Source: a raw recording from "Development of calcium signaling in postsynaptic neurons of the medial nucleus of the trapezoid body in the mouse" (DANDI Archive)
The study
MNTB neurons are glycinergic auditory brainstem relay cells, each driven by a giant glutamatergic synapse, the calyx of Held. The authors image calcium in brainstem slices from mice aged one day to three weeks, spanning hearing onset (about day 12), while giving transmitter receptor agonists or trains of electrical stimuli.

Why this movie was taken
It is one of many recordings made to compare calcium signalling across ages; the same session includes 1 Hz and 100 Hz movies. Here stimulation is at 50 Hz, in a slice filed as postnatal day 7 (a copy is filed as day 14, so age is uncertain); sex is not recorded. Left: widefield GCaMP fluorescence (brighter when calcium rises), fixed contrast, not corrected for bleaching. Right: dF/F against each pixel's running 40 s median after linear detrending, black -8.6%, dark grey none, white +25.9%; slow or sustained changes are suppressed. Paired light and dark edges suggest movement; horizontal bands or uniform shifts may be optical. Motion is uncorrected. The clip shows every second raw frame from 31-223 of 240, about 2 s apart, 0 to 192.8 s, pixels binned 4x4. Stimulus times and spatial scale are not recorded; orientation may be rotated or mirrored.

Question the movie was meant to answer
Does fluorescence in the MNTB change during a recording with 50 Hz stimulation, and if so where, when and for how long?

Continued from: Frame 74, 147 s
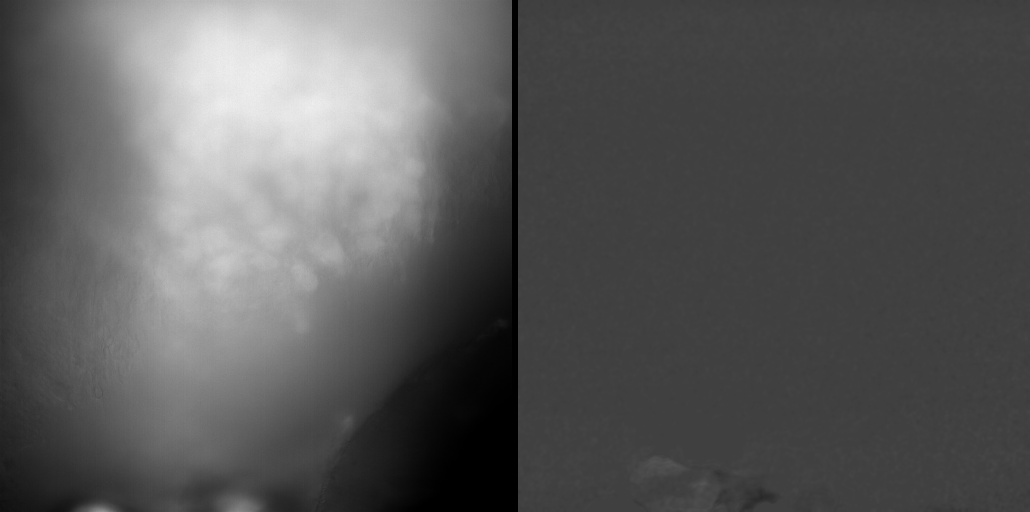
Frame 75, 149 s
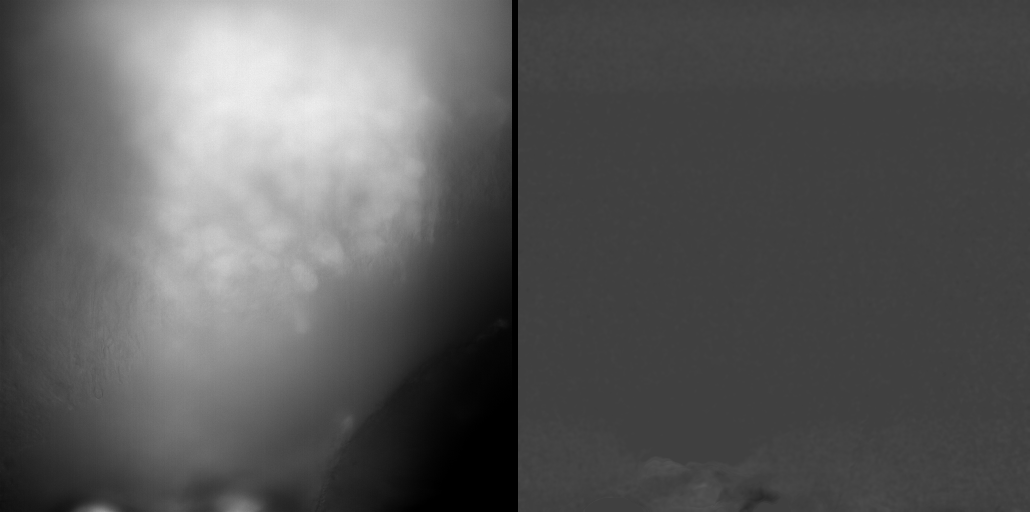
The principal neurons remain between responses, with no soma rising above its neighbours across these 2 s and baseline GCaMP in the cluster essentially unchanged. The dF/F lifts very slightly over the upper cluster, but the lift ends along a straight horizontal line that cuts through the crowded somata and continues into the tissue on both sides. A weaker lift covers the opposite margin, including the nearly dark corner. Calyces drive individual neurons, so synaptic calcium entry should not stop along such a line; this is most likely the paired optical band again, now in its brighter phase.

The somata between the bands stay flat and show no relief, so neither a sizeable calcium transient nor appreciable slice movement is evident there. A very small response in the upper cluster could be hidden under the band. At the margin, the lighter patch keeps fading, consistent with the running median catching up after the debris or bubble moved.

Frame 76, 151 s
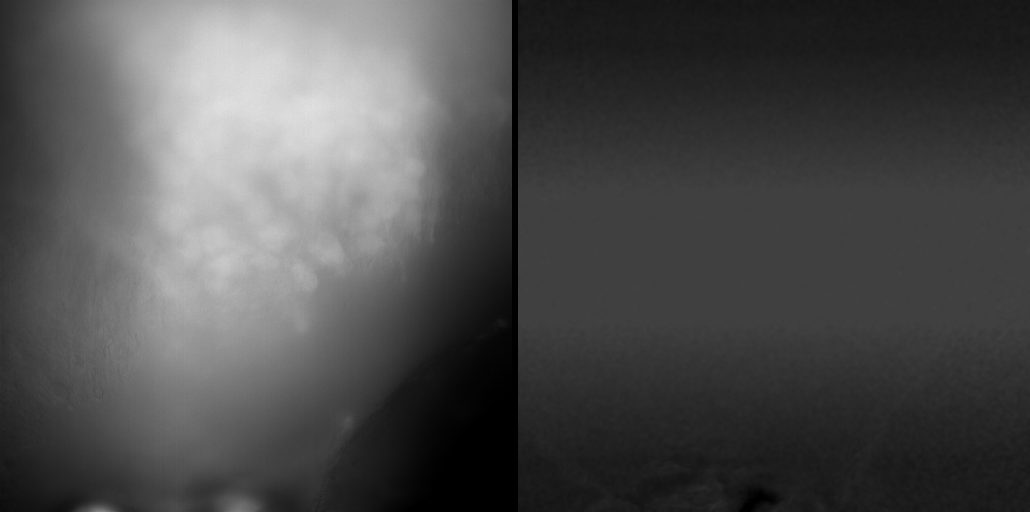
The principal neurons still show no calcium response at 151 s. The upper cluster loses GCaMP brightness within 2 s, but the neuropil beside it loses a similar fraction at the same level, and a matching dark band covers tissue and the nearly empty corner at the opposite margin. If pumps and exchangers were clearing calcium, the loss should be largest in neurons that had been loaded, and none was raised at 149 s. Inhibition of resting activity would also be expected to pick out cells rather than deepen smoothly toward two opposite edges.

The faint lift at 149 s has therefore given way to a dip in much the same regions, which supports one optical source for both phases, probably uneven light or exposure. Somata in the middle of the cluster stay flat and without relief, so neither a sizeable synaptic response nor slice movement is evident there. A small response in the upper cluster could be masked. The dark marginal patch mostly deepens with the band.

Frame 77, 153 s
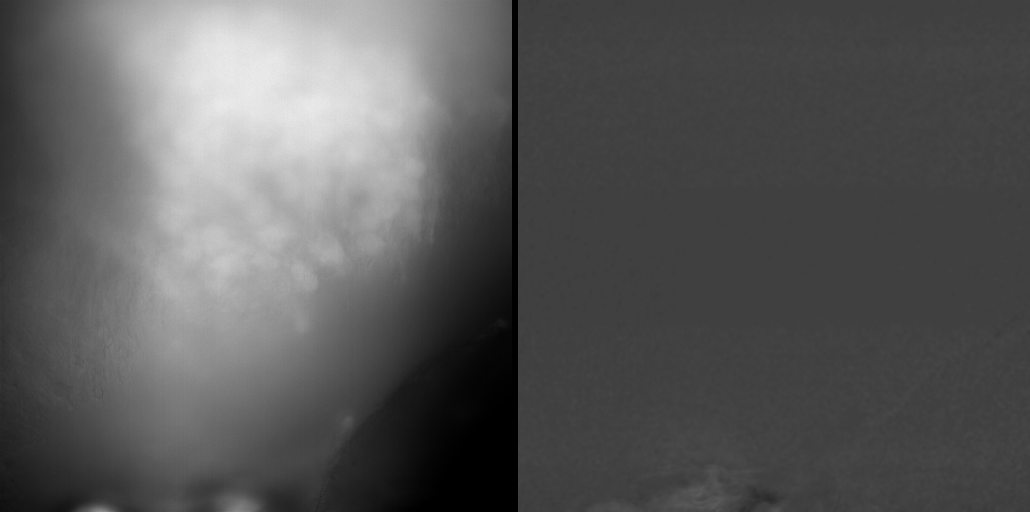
The principal neurons remain between responses at 153 s. The upper cluster regains its GCaMP brightness within 2 s, but neuropil and the nearly empty corner recover with it, and the dF/F returns almost to uniform without any soma standing out. A calyx-driven train should load neurons above the tissue between them, so this is the end of the optical dip rather than calcium entry. With the band lifted, the upper cluster shows no raised somata, so no sizeable, lasting response was hiding beneath it at 151 s; a small transient that had already cleared remains possible.

The crowded somata show no paired edges, and only a very faint line marks part of the oblique tissue boundary, so any slice movement is slight. At the margin, a lighter patch reappears beside a shrunken dark one. Part of this is the band lifting, and the rest is probably debris or a bubble still shifting, since no soma is recognisable there.

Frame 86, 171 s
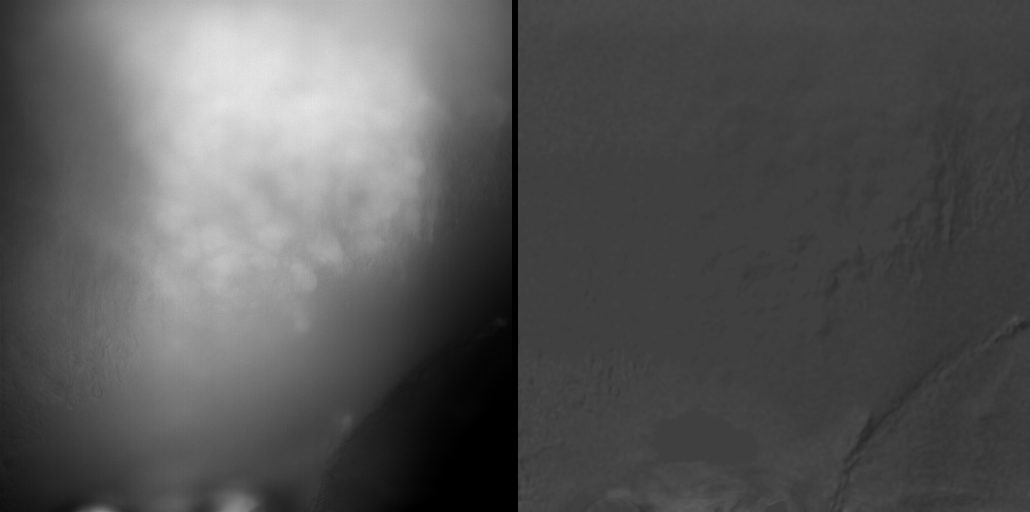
The principal neurons still show no calcium response through 171 s, but the slice under them begins a slow displacement. A dark line appears along the oblique tissue boundary at 159 s, then deepens to 171 s and gains a light flank. From 165 s, relief also grows on the streaks and on somata at the neighbouring edge of the cluster. Calyx-driven calcium should rise quickly and fill cell bodies; these changes build over about 12 s and trace borders, including that of the nearly empty corner, so the dark crescents beside somata are probably not calcium falling.

The cluster, the neuropil on its far side and the tissue boundary all move in the same direction by a similar amount, around a twentieth of a soma's width. The slice is therefore mostly sliding as one piece, and the weaker relief on the far side largely reflects lower edge contrast. Perfusion, mechanical relaxation or drift of the stage could cause this. The cluster also dims by about 3% from 153 s, as neuropil does by a little less; bleaching or focus explains that better than a change in calcium. The dip at 157 s is the paired optical band again, gone by 159 s.

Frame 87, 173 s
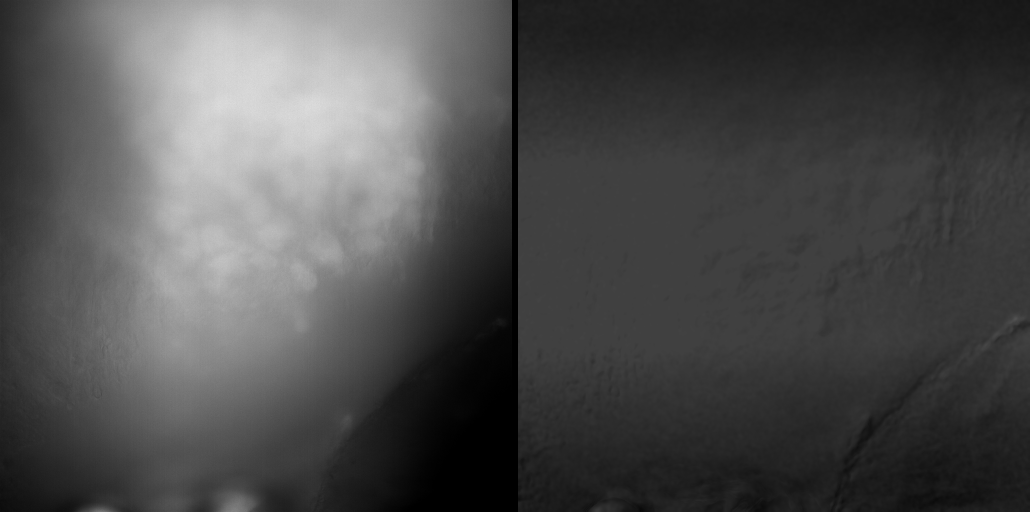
The principal neurons still show no calcium response at 173 s: no soma fills with signal, and the crowded somata in the middle of the cluster stay near baseline. The upper cluster loses GCaMP brightness within 2 s, but neuropil at the same level dims with it, and a matching dip covers tissue and the nearly empty corner at the opposite margin. Calcium clearance would be strongest in neurons that had been loaded, and none was at 171 s, so this is most likely the paired optical band again. It could mask a small response in the upper cluster.

The slow displacement persists separately beneath the band. The dark crescents beside somata keep much the same shape and place, and the tissue boundary keeps its paired edges. Faint relief is also a little more extensive among the streaks on the cluster's far side, which weakly favours a shift shared across the slice over a local deformation. Neither change points to a train recruiting the calyces.

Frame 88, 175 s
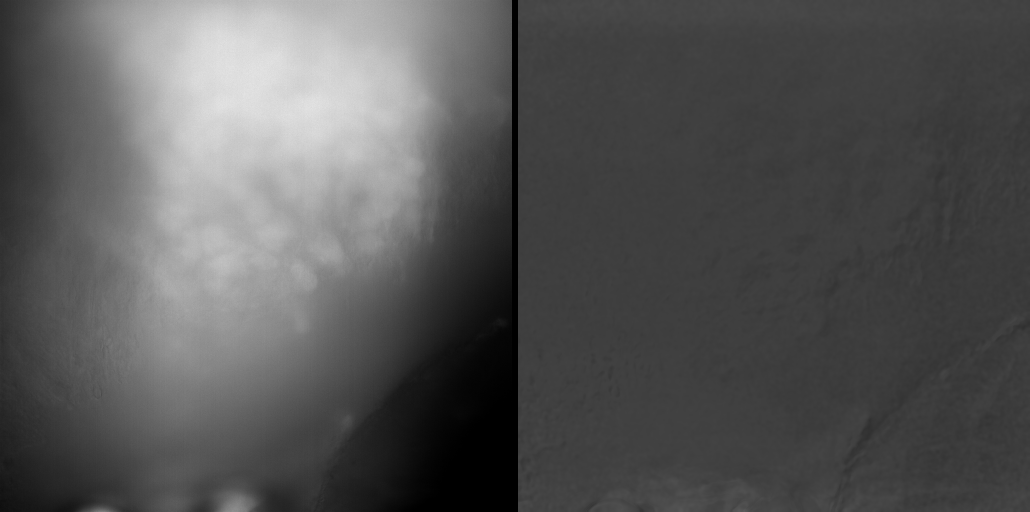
The principal neurons remain between responses at 175 s. The upper cluster regains its GCaMP brightness within 2 s, but the neuropil and nearly empty corner recover with it and the dF/F flattens without any soma standing out, so this is the end of the optical dip rather than calyx-driven calcium entry. With the band gone, no sizeable, lasting response is left in the upper cluster; a small transient that had already cleared cannot be excluded.

The slice's slow displacement now seems to be easing. The dark crescents beside somata, the relief on the streaks and the paired edges of the tissue boundary all weaken together without changing place. Calcium recovering in the neurons would not also soften the boundary, so the tissue has probably moved partly back, although the running median may be absorbing some of the shift. Because every edge weakens at once, a movement shared across the slice looks likelier than a local deformation.

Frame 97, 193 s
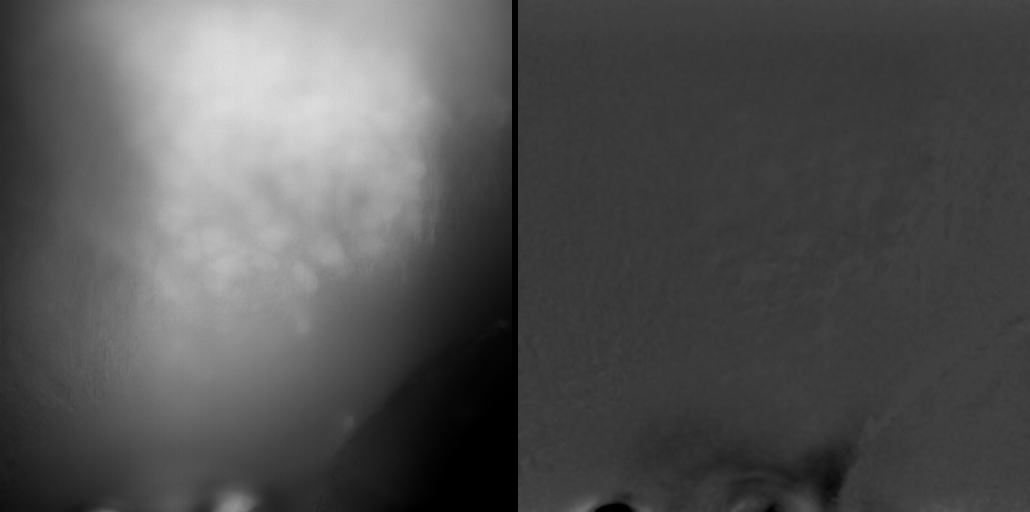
The principal neurons show no new calcium response through 193 s, while the slice shifts back past its median position. The dark line on the tissue boundary is nearly gone at 177 s and returns with reversed contrast by 181 s. It strengthens to 189 s as light edges grow on the streaks and nearby somata. Calcium entry would fill cell bodies, so this is the slow displacement reversing. The slice passes the place it held at 153 s and returns part of the way toward where it lay before 92 s.

By 193 s the boundary and streaks are almost flat, yet faint mottling persists among the somata, so a uniform sideways shift no longer explains everything; focus or slight deformation probably contributes. A dark patch spreads over tissue beside the marginal bodies at the same time, probably a shadow from a bubble or debris moving again. The cluster dims diffusely to about 6% below its level before 90 s, singling out no neuron, which fits bleaching and defocus.

Across the clip, the rise that began at 92 s is the only candidate response to a 50 Hz train. Its timing fits a stimulus, but it was shared by somata and surrounding tissue, so calcium in principal neurons is not separated from neuropil signal and optical change.

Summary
Each MNTB principal neuron normally fires when its calyx of Held releases glutamate. Calcium then enters through NMDA receptors and voltage-gated channels, and buffers, pumps and exchangers clear it. At 50 Hz, impulses arrive faster than GCaMP decays, so recruited neurons should show a summed rise, soma by soma. The cluster was quiet until 90 s. At 92 s its fluorescence stepped up by about 5%, reached 7% above its earlier level at 96 s, fell to 4% by 100 s and returned to that level shortly after 140 s. Neuropil on both sides rose as much or more, and somata gained no more than the tissue between them. Signal then kept falling, to about 6% below the earlier level, plausibly through bleaching and defocus.

The slice also deformed from 92 s, most at 96 s, when probable gas bubbles appeared at the margin. A slower displacement built from 159 to 173 s and reversed by 189 s. Paired bands came and went within seconds (for example 2, 46, 74, 90, 151 and 173 s), crossing cells and nearly empty tissue alike, so they are probably optical.

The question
Yes, fluorescence in the MNTB changes, with one candidate response starting between 90 and 92 s. It covers the cluster and the tissue around it. It builds for about 4 s, falls quickly to 100 s, and leaves a tail of about 40 s that is probably partly optical. The running median hides most of it in the dF/F. Three companion recordings from other mice also begin to rise at 90 to 92 s, so a train at about that time is likely, although no stimulus time is stored. The movie does not show that principal neurons carried the rise: no soma stands out from its surroundings, and movement and bubbles coincide with it. The brief dims of the upper cluster at 46, 56, 74, 84, 90, 139, 151, 157 and 173 s are shared with tissue beside it and the dark corner. They are not calcium responses. Weak, sparse or brief somatic responses could be missed at 2 s sampling.

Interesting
1. The rise at 92 s is diffuse here, whereas a few somata stand out in a companion recording at 100 Hz. This slice's somata are blurred, so deeper neurons, axons and neuropil may dominate the light. Activity-evoked swelling can also change light in slices (PMC3585794). I am fairly confident that the event follows the stimulus, but unsure how much of it is calcium. Repeating the train with tetrodotoxin or glutamate blockers, beside a calcium-insensitive fluorophore, would separate these.

2. The bubbles appear within about 4 s of the rise, and a similar body appears at the same time in a companion recording at 50 Hz. Current at a stimulating electrode may have made gas that pushed the tissue. Confidence is moderate, because no electrode is visible. A train with synaptic transmission blocked, or imaging of the electrode tip, would test it.

3. No spontaneous somatic calcium events are recognisable. In living mice before hearing onset, MNTB neurons fire in bursts driven by the cochlea (PMC8871368), so a slice without that input might be quiet. Confidence is low, because sampling is slow and the dF/F suppresses lasting changes. Faster imaging with paired patch recording would test it.

